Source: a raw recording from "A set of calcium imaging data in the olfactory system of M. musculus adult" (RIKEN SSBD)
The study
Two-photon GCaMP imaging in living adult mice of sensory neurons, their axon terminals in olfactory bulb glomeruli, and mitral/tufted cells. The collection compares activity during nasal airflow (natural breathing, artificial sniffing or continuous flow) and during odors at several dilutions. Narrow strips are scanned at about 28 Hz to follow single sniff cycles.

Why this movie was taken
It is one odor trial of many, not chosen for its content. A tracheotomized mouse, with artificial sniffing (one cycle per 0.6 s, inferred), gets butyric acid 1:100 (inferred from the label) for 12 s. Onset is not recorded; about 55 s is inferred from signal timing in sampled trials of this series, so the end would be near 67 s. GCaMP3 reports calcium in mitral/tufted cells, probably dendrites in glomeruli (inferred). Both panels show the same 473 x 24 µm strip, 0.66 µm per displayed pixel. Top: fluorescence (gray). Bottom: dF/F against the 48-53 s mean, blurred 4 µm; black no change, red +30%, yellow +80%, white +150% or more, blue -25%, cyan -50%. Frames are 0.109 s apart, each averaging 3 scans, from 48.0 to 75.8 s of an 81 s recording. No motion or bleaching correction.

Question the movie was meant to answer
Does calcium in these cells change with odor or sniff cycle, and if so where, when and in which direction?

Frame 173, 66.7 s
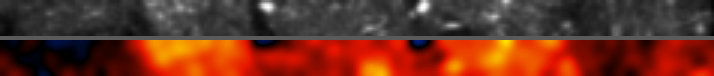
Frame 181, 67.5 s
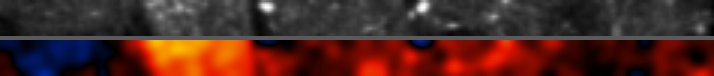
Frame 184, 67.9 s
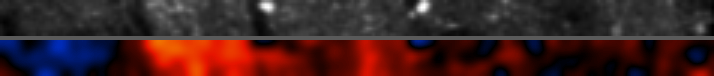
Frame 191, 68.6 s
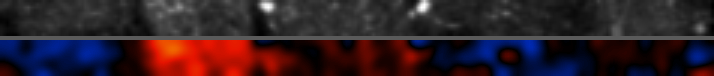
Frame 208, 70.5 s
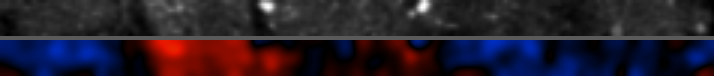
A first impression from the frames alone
One glomerulus-like domain rises and pulses more deeply just as its neighbours lose odor drive. The other domains fall together after 67.0-67.1 s. The holdout instead climbs from about +33% (66.9 s) to +48% (67.4-67.5 s), then makes a pulse from about +34% to +55% and back to +28% (68.0-68.6 s). That 20-point pulse is larger than its usual 9-12% beat early in the odor. Its mean level was similar at about 65 s, so indicator saturation alone does not explain the earlier shallow beats. Lingering odor explains continued drive, but not why the modulation deepens. A guess is that active neighbours restrained these mitral/tufted cells through interneurons and released them at odor end. Alternatives are a late or irregular beat (it also swung by about 20 points near 65 s) or a clean-air sniff that alternately clears and re-exposes its sensory neurons. The notes treat persistence but not this change in depth.

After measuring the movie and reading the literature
One slow-fading glomerulus; no consistent deeper pulses after odor
One patch of smell-relay dendrites kept pulsing with each artificial sniff for seconds after its neighbours fell silent in all four recordings, but its pulses grew clearly larger than during the odor in only one of the four, so release from its neighbours' restraint is not supported.

When an odor stops, is a still-active glomerulus freed from the restraint of neighbours that have just gone quiet? The first reader guessed so because one domain climbed and then made a deep sniff pulse as others fell. The count speaks against it: a pulse deeper than every odor-period beat appears in 1 of 4 trials for the whole domain.

The event itself is in the pixels. In trial 15 the domain goes from +33% to +49%, back to +34%, then +55% and +29% in colour units. Sub-strips pulse together, the bright profile does not move and nothing is clipped. Detrended, the pulse is 53 points against a maximum of 41.5 in that trial's odor beats, and 1 of 64 odor beats across trials is as deep. A sine-fit measure is less kind: 5 of 64. The climb before it is ordinary; steps as high occur in 3 of 13 earlier positions.

Depth change by trial is +17.0, -6.3, -3.5 and 0.0, pooled p = 0.32. The measure works, since it shows the branch domain losing 56-61 points in 4 of 4. One result favours the reader: the domain core in trial 11 also exceeds its odor beats, though only by peak-to-peak. A small, variable effect therefore stays open. Against restraint, the domain's fluctuations during odor go with its neighbours' in 14 of 16 pairs, although shared input could mask an inverse relation.

What repeats in 4 of 4 is persistence: half-times of 1.85-2.93 s against 0.43-0.87 s. Beats also arrive 82-123 ms earlier after odor in 4 of 4, less clearly in trial 13; simulated decay or smoothing does not mimic this. That may help shape the uneven peaks, but the cause is untested, with no airflow or valve trace.

All this is one domain, in one field of one mouse. Averaging three scans per frame leaves about 5.5 frames per beat, so the height of any single pulse is uncertain. Mechanism was not tested: sensory-axon imaging and GABA block are missing.

The nearest paper opened, PMC8059884, reports glomerulus-specific slow return after odor, and weaker inhalation coupling at higher concentration, in glutamate input to these dendrites. PMC13066794 suggests release from inhibition for other post-odor responses. The source paper was not found. What is left as new is small: mainly the timing shift, which the source study may already treat.

Conclusion: a real but single deep beat, in a glomerulus with ordinary slow fading.

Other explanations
1. Release from lateral inhibition (first reader's guess), about 7%. For: trial 15's pulse; trial 11's core. Against: no pooled gain. Holdout's cycle-to-cycle residuals are positively correlated with its neighbours in 14 of 16 pairs and 13 of 16 by first differences (negative -0.21 to -0.28), where mutual restraint would favour negative. Shared input or scattered light may hide an inverse relation. The needed tests, GABA block and axon imaging, cannot be run here.

2. Change of beat timing at odor end giving fused and unevenly spaced peaks, about 35% as a contributor to the particular shapes at 67.2-68.6 s (can act within the best explanation). For: beats shift earlier in 4 of 4; gaps of 0.98 then 0.65 s in trial 15 and 0.44 then 0.76 s in trial 11. Against: the shift is in all four, the large pulse in one. No airflow or valve record.

3. Indicator saturation flattening earlier beats, about 30% as a contributor to the climb in relative depth. Against a sole role: depth ranges from 13 to 41 within trial 15's odor cycles, including 13 and 33 at nearly equal means of 127.

4. Motion or focus, about 3%. Against: checks. Slow axial drift is not measured.

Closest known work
Nearest: PMC8059884 (opened). Glutamate input to mitral/tufted dendrites in mouse includes 'prolonged increases that returned slowly to baseline after odorant offset', varying between glomeruli for one odor; inhalation coupling decreases with concentration. Same: glomerulus-specific slow fade. Differs: glutamate sensor, shorter odors; passages read do not treat beat depth or phase at offset. Left as new here: little beyond an example in GCaMP3, plus the beat-timing shift.

PMC13066794 (opened): persistent OFF responses in mouse mitral/tufted glomeruli; release from inhibition suggested, not tested. Differs: awake, OFF ensembles largely separate from ON ones.

PMC3578271 (passages read): juxtaglomerular cells with OFF responses and rebound spiking. Differs: other cells.

PMC6397952 (passages read): some mitral/tufted cells respond to concentration decrements. Differs: spikes of units.

PMC3761593, Patterson et al. 2013 (could not be opened; title seen in a reference list): odor afterimage.

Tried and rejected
Pooled depth gain at odor end: not found. Depth repeated in three sub-strips and with a sine fit: the sine fit weakens trial 15's excess (5 of 64 odor cycles as deep; left sub-strip not an excess), while the core strengthens it (0 of 64 by peak-to-peak, 2 of 64 by sine). Step in mean: ordinary. Seesaw with neighbours: not found. Motion, clipping: not the cause of the 68.2 s pulse. Decay slope, amplitude loss and smoothing as causes of the phase shift: simulated, 0 to -1 ms. My first motion mask flagged many trial-13 frames at odor onset, where brightness changes; a local-outlier mask was used instead and the depth result was unchanged. Trial 13 still loses three frames at cycle +2.

Excerpting: each frame averages 3 scans (0.109 s, about 5.5 frames per beat), which blunts and jitters peak heights, so a single large pulse is weaker evidence than it looks. The first reader's 20-point pulse is also in colour units without offset subtraction. The persistence and neighbour collapse are far too large for this to explain.

